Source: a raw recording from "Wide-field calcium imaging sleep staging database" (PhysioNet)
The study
A collection of GCaMP recordings from 12 mice at 16.81 Hz, divided into 10 s epochs that the authors scored as wake, NREM sleep, REM sleep or artefact. It pairs cortex-wide calcium imaging with sleep staging.

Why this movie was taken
It is one recording of many, from mouse Ms5; this minute was picked to include a change of state if there was one, not for any event seen. The authors' scores are NREM (0-20 s), awake (20-30 s), NREM (30-60 s). No stimulus or treatment is stated. It is a live widefield view of the whole dorsal cortex, front apparently up; single cells are not resolved. Grey shows the processed GCaMP calcium signal: mid-grey is baseline, white +1.1%, black -1.1%; outside the brain is black. One contrast is used throughout. The 504 frames cover 0-60 s (about 0.12 s apart), each the mean of 2, enlarged 4-fold. Scale is not recorded. The whole-brain mean appears to have been removed, so shared slow waves are hidden and regions can look opposed.

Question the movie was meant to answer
How is relative calcium activity distributed across the dorsal cortex over time, and does its pattern differ between epochs scored as different states?

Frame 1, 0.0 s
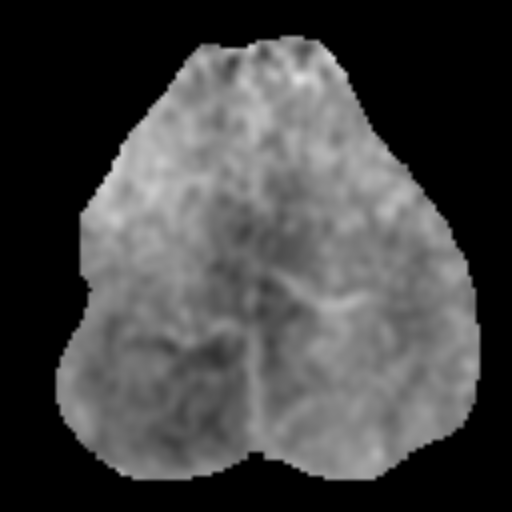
The system is the dorsal cortex of a living mouse: frontal and motor areas at the front, somatosensory cortex on the flanks, retrosplenial cortex along the posterior midline and visual cortex behind. Neurons that fire admit calcium, which binds GCaMP and raises its fluorescence, so each point pools many cells and their processes. In other NREM recordings, cortical neurons alternate between depolarised, firing up states and silent down states, often as waves travelling across areas; on waking, neuromodulators such as acetylcholine and noradrenaline suppress that alternation and activity becomes more local. The recording asks whether this spatial pattern changes as the mouse passes from scored NREM to wake and back.

The cortex is now in scored NREM, with a modest front-to-back imbalance. Frontal and anterolateral cortex sit somewhat above baseline, while medial parietal and retrosplenial cortex fall below it, as does much of the left posterior cortex, including probable visual areas (left assumes an unmirrored view). The opposite visual cortex stays near baseline. With the shared mean removed, lower means less active than the rest, not necessarily silent. The midline sinus and branching veins stand out, probably from incompletely corrected blood absorption or movement, so those lines are not neural. One frame cannot show a slow wave.

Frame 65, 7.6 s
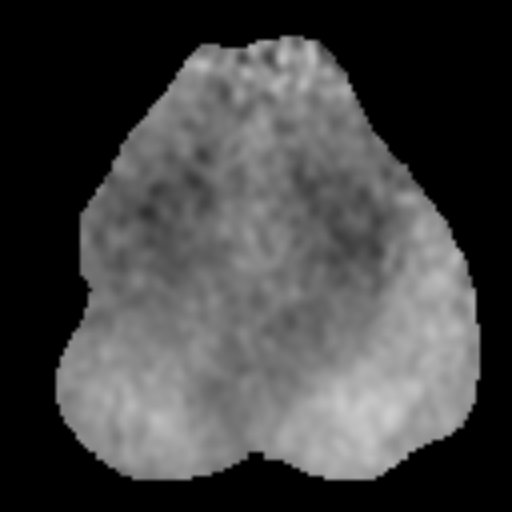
The cortex, still in scored NREM, has reversed its opening imbalance: visual and posterolateral cortex now sit above the rest, while motor and anterolateral somatosensory territory in both hemispheres falls below. It got there through several patterns about a second apart, not by steady drift. Relative activity was nearly even, then highest along the midline with both flanks low, the right lateral somatosensory cortex about three times deeper than the left. It was next highest in lateral somatosensory cortex on both sides, around 4.5 s, before the posterior areas came to dominate from about 5.5 s.

This largely mirrored turnover suggests populations coupled through the callosum and shared thalamic input. A single neocortical down state lasts about 0.2 s in sleeping rats (PMC6554409), so these areas were probably shifting their average firing across several up and down states. The match is imperfect, since the right posterolateral rise extends farther forward, into lateral somatosensory cortex. Mean removal exaggerates opposition.

The side veins fell below their surroundings by about 2.4 s and stayed there until 5.2 s, the right more strongly; the sinus joined clearly only after 4.3 s. From about 3.3 to 5.5 s adjoining extreme high and low patches stood at the frontal pole. Movement or blood-volume change explains these better than firing.

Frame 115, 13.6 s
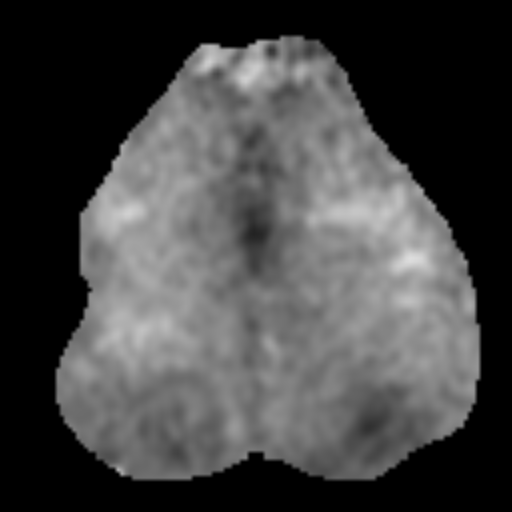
The cortex, still in scored NREM, kept its posterior bias for about four seconds, then reorganised within one or two. Visual and posterior parietal areas stayed above motor and anterolateral somatosensory cortex until 11.6 s, with varying strength. By now visual cortex has fallen below baseline on both sides, while somatosensory patches are raised, more extensively on the right, where lateral cortex rose first. Medial frontal cortex is also low, in a patch broader than the sinus. A bias held for seconds fits a slow shift in how strongly each area fires better than single up or down states, and no wavefront is resolved.

The sinus darkened around 8.6 s and, with both side branches, strongly from about 12 to 13 s, recovering within a second or so each time. Vessels carry little GCaMP signal, so subtracting a high shared mean could push them negative, and they may hint at hidden cortex-wide up states. Blood volume and movement remain possible.

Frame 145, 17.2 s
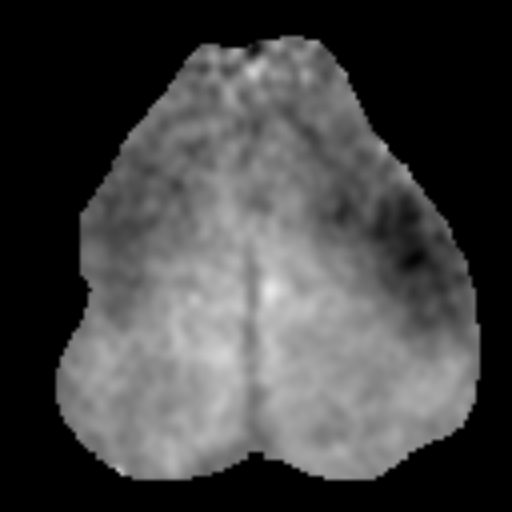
The cortex, still in scored NREM, shifted its relative activity backward and toward the midline over about three seconds. Visual cortex on both sides and medial frontal cortex first fell further, lowest around 14.6-15.1 s, while somatosensory and parietal cortex rose, most strongly on the right. By 16.0 s the front of that raised territory had faded, and its remaining part lay farther back in both hemispheres. Visual cortex then recovered, and now lateral somatosensory cortex is low, deepest on the right, beneath raised retrosplenial, parietal and visual areas. The displacement is ordered, but a slow wave should probably cross the cortex in well under a second. Areas raising and lowering their firing in turn, over several up and down states, explain three seconds better.

Both side branches became equally positive against their surroundings around 14.2-14.6 s; the left then faded while the right persisted to about 15.6 s. The sinus reversed to negative by 16.0 s. A hidden cortex-wide fall in activity could lift all the vessels together, but one subtracted mean should not leave one branch lit longer, so blood volume or movement probably contributes.

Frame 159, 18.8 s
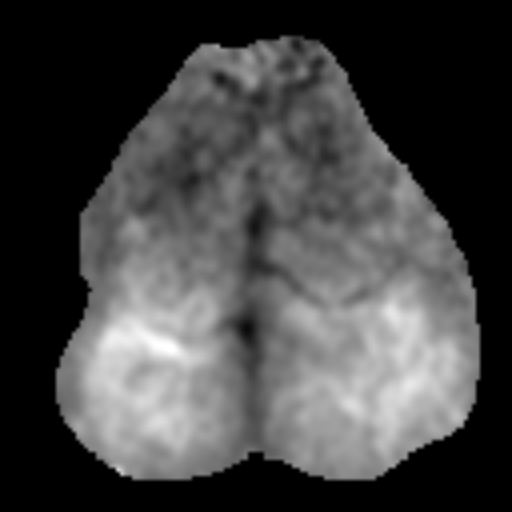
The cortex, still in scored NREM, exchanged a midline focus for high activity in posterolateral cortex. A raised focus in medial parietal or retrosplenial cortex on the right was strongest around 17.4 s and faded where it stood. Right visual cortex had been climbing meanwhile and held the hemisphere's highest activity by 17.9 s; that maximum then moved forward into posterolateral cortex by 18.8 s. On the left, the posterior parietal and visual rise was stronger and slightly earlier. Parietal cortex between the two right-hand foci stayed near baseline until after visual cortex had risen, so separate local increases explain the exchange better than excitation sweeping outward from the midline.

Lateral somatosensory cortex on the right was lowest around 17.4 s and had recovered by 18.8 s, leaving the remaining low more frontal, over motor areas on both sides. Firing there probably resumed after a second or so of reduced output.

The sinus and right vein darkened progressively from 18.3 s without an equal left branch, so blood volume or movement still probably contributes. The sharp left streak may also be vascular.

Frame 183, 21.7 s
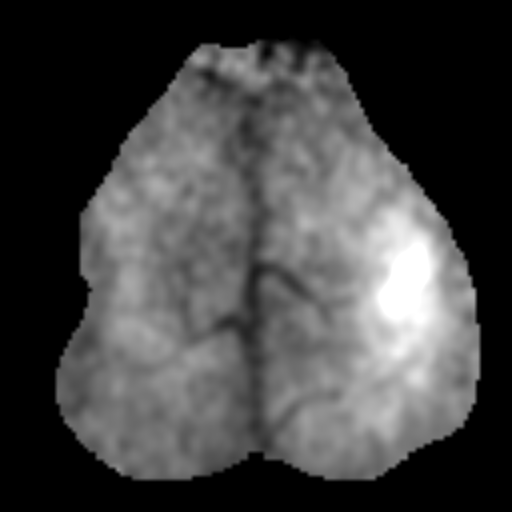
The cortex, crossing from scored NREM into scored wake, gave up its mirrored posterior pattern for a strongly right-sided rise in lateral somatosensory cortex, probably including the whisker (barrel) field. This area climbed continuously out of its own low, crossing baseline by about 18.7 s, well before the 20 s boundary. Its brightest part lay posterolaterally at first, moved forward by 20 s and then stayed in place, beyond the display range. Right anterolateral cortex rose from about 19.2 s and had nearly joined it by 21.7 s. Left lateral and anterolateral cortex rose too, but only to about +0.3-0.4%. Visual cortex and frontal areas meanwhile returned toward baseline, the right visual area least.

A sustained rise so much stronger in one hemisphere differs from the earlier bilateral turnover. It would fit awakening with whisking or touch on the opposite side, but no behaviour is shown. A partial arousal is also possible, since arousals from NREM can be local within the brain (PMC8291975). Scoring in 10 s blocks cannot time arousal exactly.

The veins faded around 21 s, then darkened again on both sides, leaving blood volume, movement and mean subtraction unresolved.

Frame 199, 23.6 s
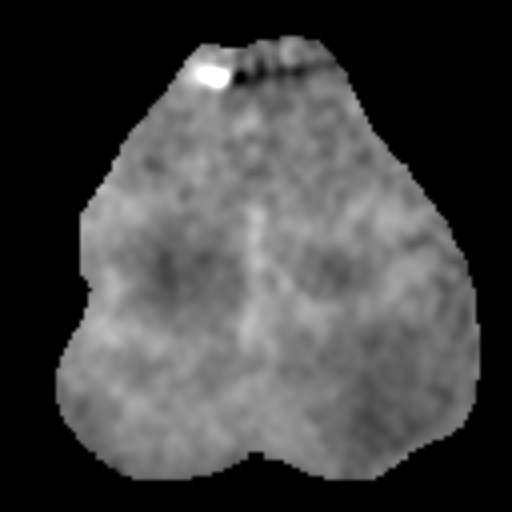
The cortex, now in scored wake, ended its right-sided activation of lateral somatosensory cortex and returned to a weak, roughly mirrored pattern. The focus was largest around 22.1 s, shrank by 22.7 s and was nearly gone by 23.6 s. That decline of about a second fits reduced firing followed by calcium clearance. The whole rise, about five seconds above baseline, remains compatible with sensory input or a local arousal.

As the focus waned, medial somatosensory (probably limb) cortex rose briefly on both sides, more on the right, peaking near 23.0 s. By 23.6 s it had dipped in both hemispheres, more on the left, so bilateral coordination persists within this wake epoch. Left visual cortex had fallen while the focus was still strong, lowest around 22.5 s. The right fell only as the focus faded, lowest around 23.2 s, and the right posterolateral area stayed low after the left had recovered.

The veins faded alongside the focus, which supports mean subtraction as a contributor. The frontal pole turned strongly dark on the right from about 21.5 s, with an adjoining bright left patch from 23.0 s. These more likely reflect movement or blood volume than firing.

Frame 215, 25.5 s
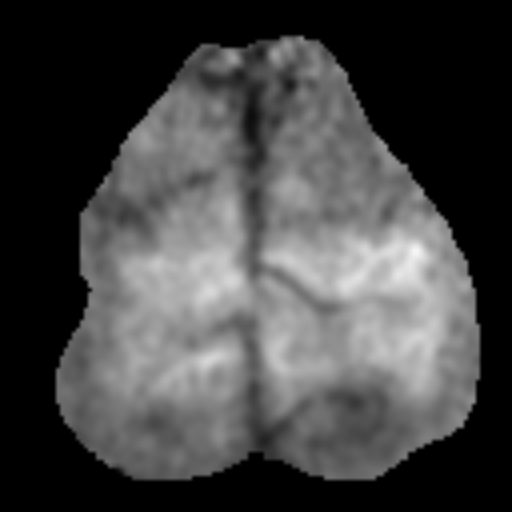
The cortex, midway through the scored wake epoch, went from weak, one-sided activity to a strong, bilateral rise in somatosensory, parietal and probably retrosplenial areas. Left posterolateral and visual cortex rose from about 23.5 s and peaked near 24.4 s, while medial somatosensory cortex on both sides was at its lowest and the left low reached its anterolateral edge. Right lateral somatosensory cortex climbed from about 24.6 s. Then, between 25.2 and 25.5 s, medial and lateral territory in both hemispheres rose almost together as visual cortex dropped, first and slightly deeper on the right.

That speed and symmetry suggest widely shared drive, through the callosum or thalamus. A slow-wave up state intruding into a block scored wake would fit, as would bodily movement and its sensory return; no behaviour is shown. Visual cortex may simply have risen less than the mean.

The sinus and branches darkened sharply on both sides with the rise, consistent with subtraction of a hidden shared increase. The right branch darkened earlier, by 24.9 s, so blood volume or movement may also contribute.

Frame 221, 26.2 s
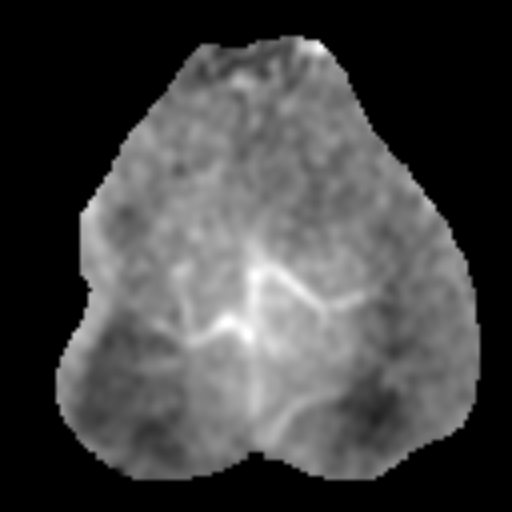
The cortex, still in scored wake, ended its bilateral activation within about half a second, and the end was less synchronous than the onset. Somatosensory and parietal cortex stayed high on both sides until 25.8 s. Lateral somatosensory cortex then dropped first, leaving the raised territory drawn in around medial parietal and retrosplenial cortex by 26.0 s, and by 26.2 s only a weak medial rise remained. Visual cortex stayed low throughout, deepest on the right near 26.0 s, while the low on the left spread into posterolateral cortex. Lateral populations probably stopped firing before medial ones, as in a slow-wave up state giving way to a down state; the end of movement-related drive could look similar.

The veins reversed from strongly negative to strongly positive as the rise collapsed, as a falling shared mean would predict. The central veins brightened by 26.0 s, however, while the frontal sinus was still dark, so a single subtracted mean cannot explain everything; local blood volume or movement probably contributes.

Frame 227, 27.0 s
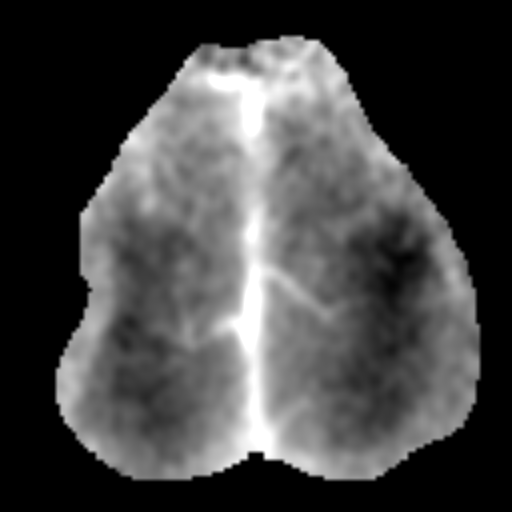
The cortex, still in scored wake, deepened its lateral low in both hemispheres, with the right leading. Right lateral somatosensory cortex had slipped below baseline by about 26.0 s, was distinctly low by 26.3 s, and by 27.0 s joined the posterolateral low in a continuous band. Its left counterpart became clearly low only around 26.7 s and stayed shallower, while the medial parietal and retrosplenial rise faded. This continues the lateral-first decline and fits lateral populations falling quiet after the bilateral rise. Loss of movement-related sensory input remains possible, and GCaMP's slow decay blurs when firing stopped.

The sinus brightened abruptly along its length at 26.7 s, then beyond the display range in places, together with much of the brain's rim. A falling hidden mean could lift such weakly labelled tissue, but the side branches dimmed meanwhile, so movement or blood volume in the sinus must probably contribute; its brightness should not be read as midline firing.

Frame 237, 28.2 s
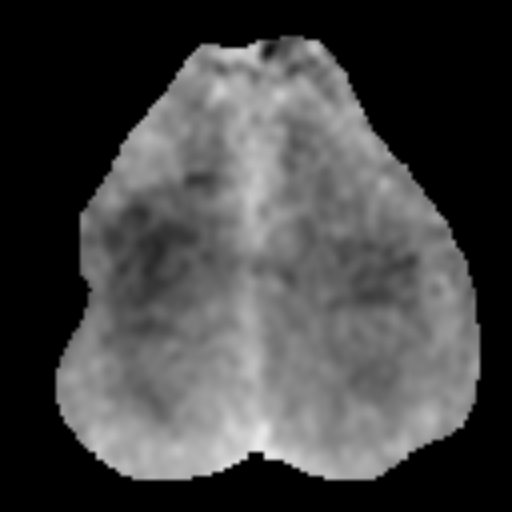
The cortex, still in scored wake, concentrated its low into lateral somatosensory areas, made it nearly mirror-symmetric, then let it lift, quickly on the right and slowly on the left. Posterolateral and probably visual cortex recovered first, on both sides between 27.0 and 27.6 s, while left somatosensory cortex kept falling and roughly matched the right by 27.6 s. The right low then lost most of its depth within about half a second and is now faint, while the left remains broader and deeper.

The right hemisphere thus led both the fall and the recovery by about half a second. That is far longer than callosal conduction should take, so the two sides were probably released separately or by inputs of different timing. The right low lasted about two seconds, roughly ten times a typical single down state in sleeping rats (PMC6554409), so it more probably reflects sustained reduced firing or several down states. Fading sensory drive after movement could also produce a paired somatosensory low, and the scored wake state cannot decide between them.

The sinus dimmed as the lows lifted and the side branches faded, which restores some weight to a recovering hidden mean, although changing blood volume or movement remains possible.

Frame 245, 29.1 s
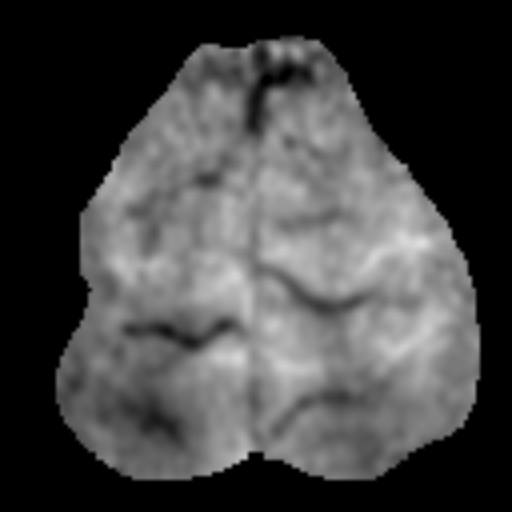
The cortex, near the end of the scored wake block, finished recovering from its paired somatosensory low and moved into relative activation of somatosensory, parietal and retrosplenial areas. Right lateral somatosensory cortex had largely recovered by 28.6 s. The left low instead held or slightly deepened medially at 28.3 s, was still visible at 28.7 s and had nearly gone by 29.0 s, so the right hemisphere's lead persisted. Right lateral cortex then rose, and by 29.1 s medial parietal and retrosplenial cortex was raised on both sides, while visual cortex was low, deeper on the left.

This resembles the 25.5 s pattern, about 3.6 s earlier, and fits populations regaining activity after a quiet spell, the right first. Renewed movement-related input is also possible.

Side branches darkened on both sides from 28.5 s, before the regional rise was clear, and the sinus lost its brightness and then reversed. A growing hidden mean could explain this, though the very dark frontal sinus suggests blood volume or movement too.

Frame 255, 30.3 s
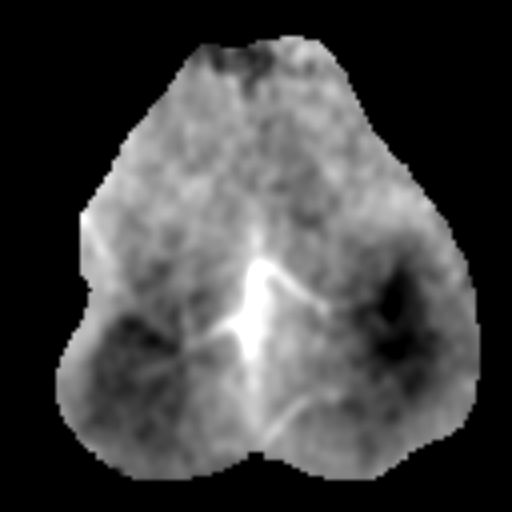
The cortex, crossing from scored wake into scored NREM, built up its bilateral activation and then lost it from the lateral areas inward. Somatosensory and parietal cortex rose until about 29.8 s, while visual and posterolateral cortex fell, earlier and deeper on the left, so the right hemisphere does not lead everywhere. By 29.9 s right lateral somatosensory cortex had begun to drop. At 30.1 s the rise was confined to medial parietal and retrosplenial cortex, and by 30.3 s it had mostly faded, leaving a deep right lateral low and a shallower left posterolateral one.

This closely repeats the sequence of 25.5-27.0 s. Medial somatosensory cortex has now peaked three times, at 23.0, 25.7 and 29.8 s, each stronger than the last. A rhythm with intervals of about three to four seconds, running across the scored boundary, suggests a drowsy or mixed state with grouped bursts of activity. Repeated movement with sensory return would also fit.

The veins again reversed from negative to strongly positive, with the frontal sinus lagging, so a falling hidden mean probably combines with blood volume or movement. The brilliant midline is therefore not retrosplenial firing.

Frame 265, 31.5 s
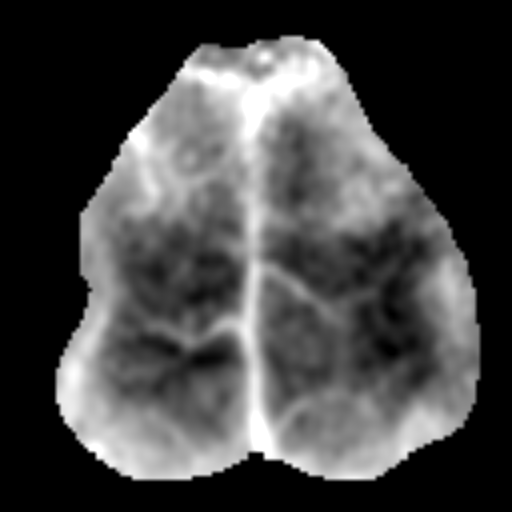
The cortex, now in scored NREM, spread its lateral low into a broad, bilateral reduction across somatosensory and parietal areas. Right lateral somatosensory cortex led again, deepening and enlarging until about 30.8 s. Left somatosensory cortex fell from 30.5 s, while the left low withdrew from visual cortex. From 30.9 s the reduction reached medial parietal cortex on both sides, so by 31.5 s the hemispheres look more alike, with the right lateral core shallower than at its peak. Left motor cortex went the other way, rising to about +0.7% near 31 s while the right stayed near +0.2%.

This order repeats 26.4-27.6 s but engages more territory, including right medial frontal cortex from 30.5 s. It fits reduced firing recruiting neighbouring and callosally linked populations. The right core has been low for over a second and a half, too long for one typical down state, and fading movement-related input remains possible.

The brightening brain rim, frontal pole and whole sinus fit weakly labelled tissue lifted by a falling hidden mean, so they need not mean firing. The sinus narrowing while the lows persist, and dark streaks beside the left vein, suggest blood volume or movement also contributes; the left frontal rise lies along a vein and may be partly vascular.

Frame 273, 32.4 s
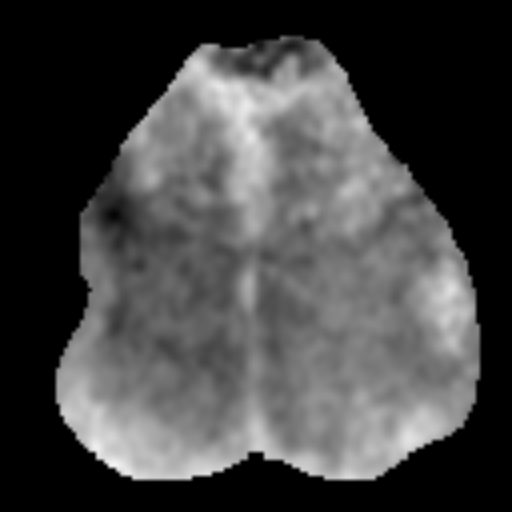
The cortex, in scored NREM, lifted its right hemisphere out of the broad bilateral low within about a second, while the left stayed down. The right lateral somatosensory core had lost most of its depth by 32.0 s. By 32.3 s most right somatosensory and parietal cortex was near baseline or only slightly below, leaving a faint low beside the midline. Left somatosensory cortex hardly changed, still about 0.4-0.5% below baseline. This extends the right-led recovery of 27.6-29.0 s into a clear imbalance between hemispheres, as if the right had resumed firing and the left had not.

Two edge areas departed from this. Far lateral right cortex, probably auditory or secondary somatosensory, stayed raised and stood out more as its surroundings recovered. Left anterolateral cortex swung from clearly raised at 31.0 s through baseline at about 31.5 s to a deep focal low by 32.4 s. Firing may have been lost there as the neighbouring low spread forward, although movement at the brain's margin could also produce it.

The side branches and sinus faded together with the right-hemisphere lows, supporting a recovering hidden mean as a contributor, though the unchanged left low and possible blood-volume change keep this uncertain.

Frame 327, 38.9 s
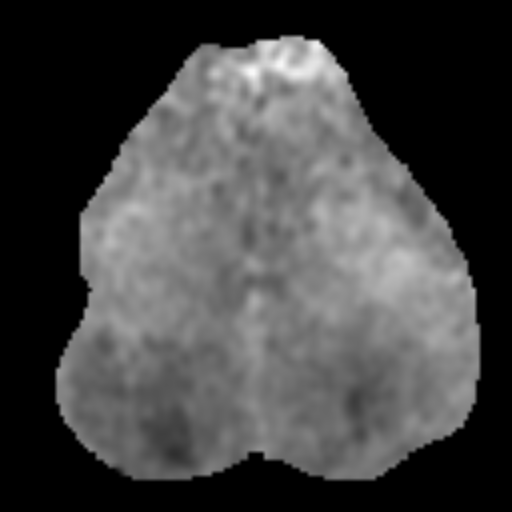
The cortex, in scored NREM, moved its relative low backward until its front-to-back balance had reversed. At 33.5 s left somatosensory and parietal cortex was still clearly low, the right only mildly so. The left anterolateral low had joined this territory, making movement at the margin less likely. By 34.6 s anterolateral cortex had recovered, and right lateral cortex had sunk again. By 36.3 s paired lows lay in posterolateral somatosensory cortex, while visual and posterior midline cortex was raised. The right low lifted first, by about half a second, and both had mostly faded by 37.8 s; now visual cortex is low on both sides beneath mildly raised somatosensory areas.

The paired changes fit callosally and thalamically coupled populations drifting up and down in excitability over several seconds, each swing probably spanning several slow waves. Regions took over from one another in place, so this is not one backward-travelling wave.

The side branches darkened on both sides around 37-38 s despite weak regional contrast, consistent with a hidden shared rise, though blood volume or movement remains possible.

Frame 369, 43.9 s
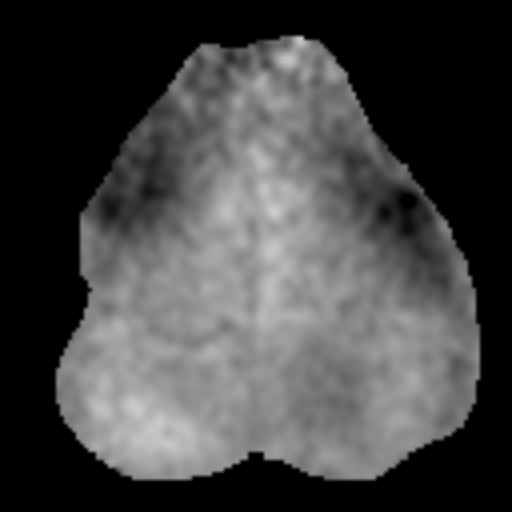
The cortex, in scored NREM, deepened its posterior low and then exchanged it for a frontal-lateral one over about three seconds. Visual cortex was lowest on both sides around 40.6 s, while somatosensory cortex was raised, most strongly on the right. Anterolateral cortex was also mildly low around 40-41 s; by 42.2 s it was back near baseline and activity was nearly even. Left visual cortex then rose, while lateral somatosensory cortex fell, clearly on the right by 43.1 s and deeply on both sides by 43.9 s. Right visual cortex recovered less.

This resembles 14.8-17.2 s, suggesting that NREM repeatedly engages the same callosally and thalamically linked networks, with posterior and anterolateral populations probably taking turns at lower excitability. Each low lasts a second or more, longer than a typical single down state, and the even interval means no continuous wave is shown.

Both side branches brightened at 39.7-40.6 s, as a falling hidden mean would predict, but the right outlasted the left and the frontal pole darkened, so blood volume or movement probably contributes.

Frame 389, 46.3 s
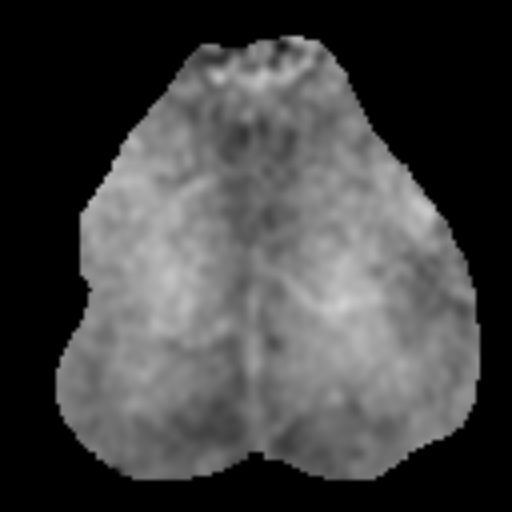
The cortex, still in scored NREM, released its paired anterolateral low and moved the relative reduction to the midline and back of the brain. Lateral somatosensory cortex stayed deeply low until about 44.7 s, then recovered, the right ahead of the left by roughly half a second, as in earlier recoveries. Posterolateral visual cortex was highest around 44.3-44.9 s, on the right too, so its weaker recovery there was partly a delay. Posteromedial cortex (retrosplenial or medial visual) fell from 45.1 s, more on the left, followed by medial frontal cortex by 45.9 s, leaving somatosensory and parietal areas raised. Right lateral somatosensory cortex proper began to fall below baseline around 46.2 s.

This partly recalls the 14.8 s pattern, with a shallower and more medial posterior low, and is consistent with recurring linked networks. A return to posterior lows after nearly six seconds is slow for single slow waves, so a slower excitability fluctuation probably groups them; mean removal exaggerates the exchange.

Both side branches brightened together as the new pattern formed, as a falling hidden mean would predict, though blood volume or movement may contribute.

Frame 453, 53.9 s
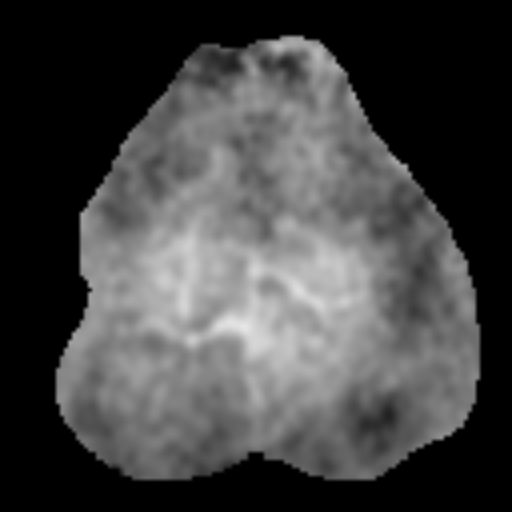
The cortex, still in scored NREM, moved its relative low from visual areas to anterolateral somatosensory cortex, leaving medial somatosensory and parietal cortex the most active. Left visual cortex was low throughout by 47.6 s, with its lateral border deepest at 48.8 s; the right visual low was deeper, about 0.7% below baseline near 49.3 s. Both recovered while frontal and anterolateral areas stood higher at 50.1 s. By 51.4 s lateral somatosensory cortex had fallen on both sides. Medial somatosensory cortex stayed above baseline throughout and strengthened with medial parietal cortex, so the rise is now strong and bilateral.

The pattern has the layout of 26.0 and 30.1 s, but it has built over seconds without the abrupt collapse, so it need not be an up state ending. The bright side branches fit a falling hidden mean, so medial cortex may merely be less reduced than the rest, though blood volume could contribute.

Right lateral cortex has stayed low since about 46.3 s with varying depth, and the right visual low has returned in nearly the same place. These probably reflect locally reduced firing outlasting single slow waves, though a fixed vascular influence is possible.

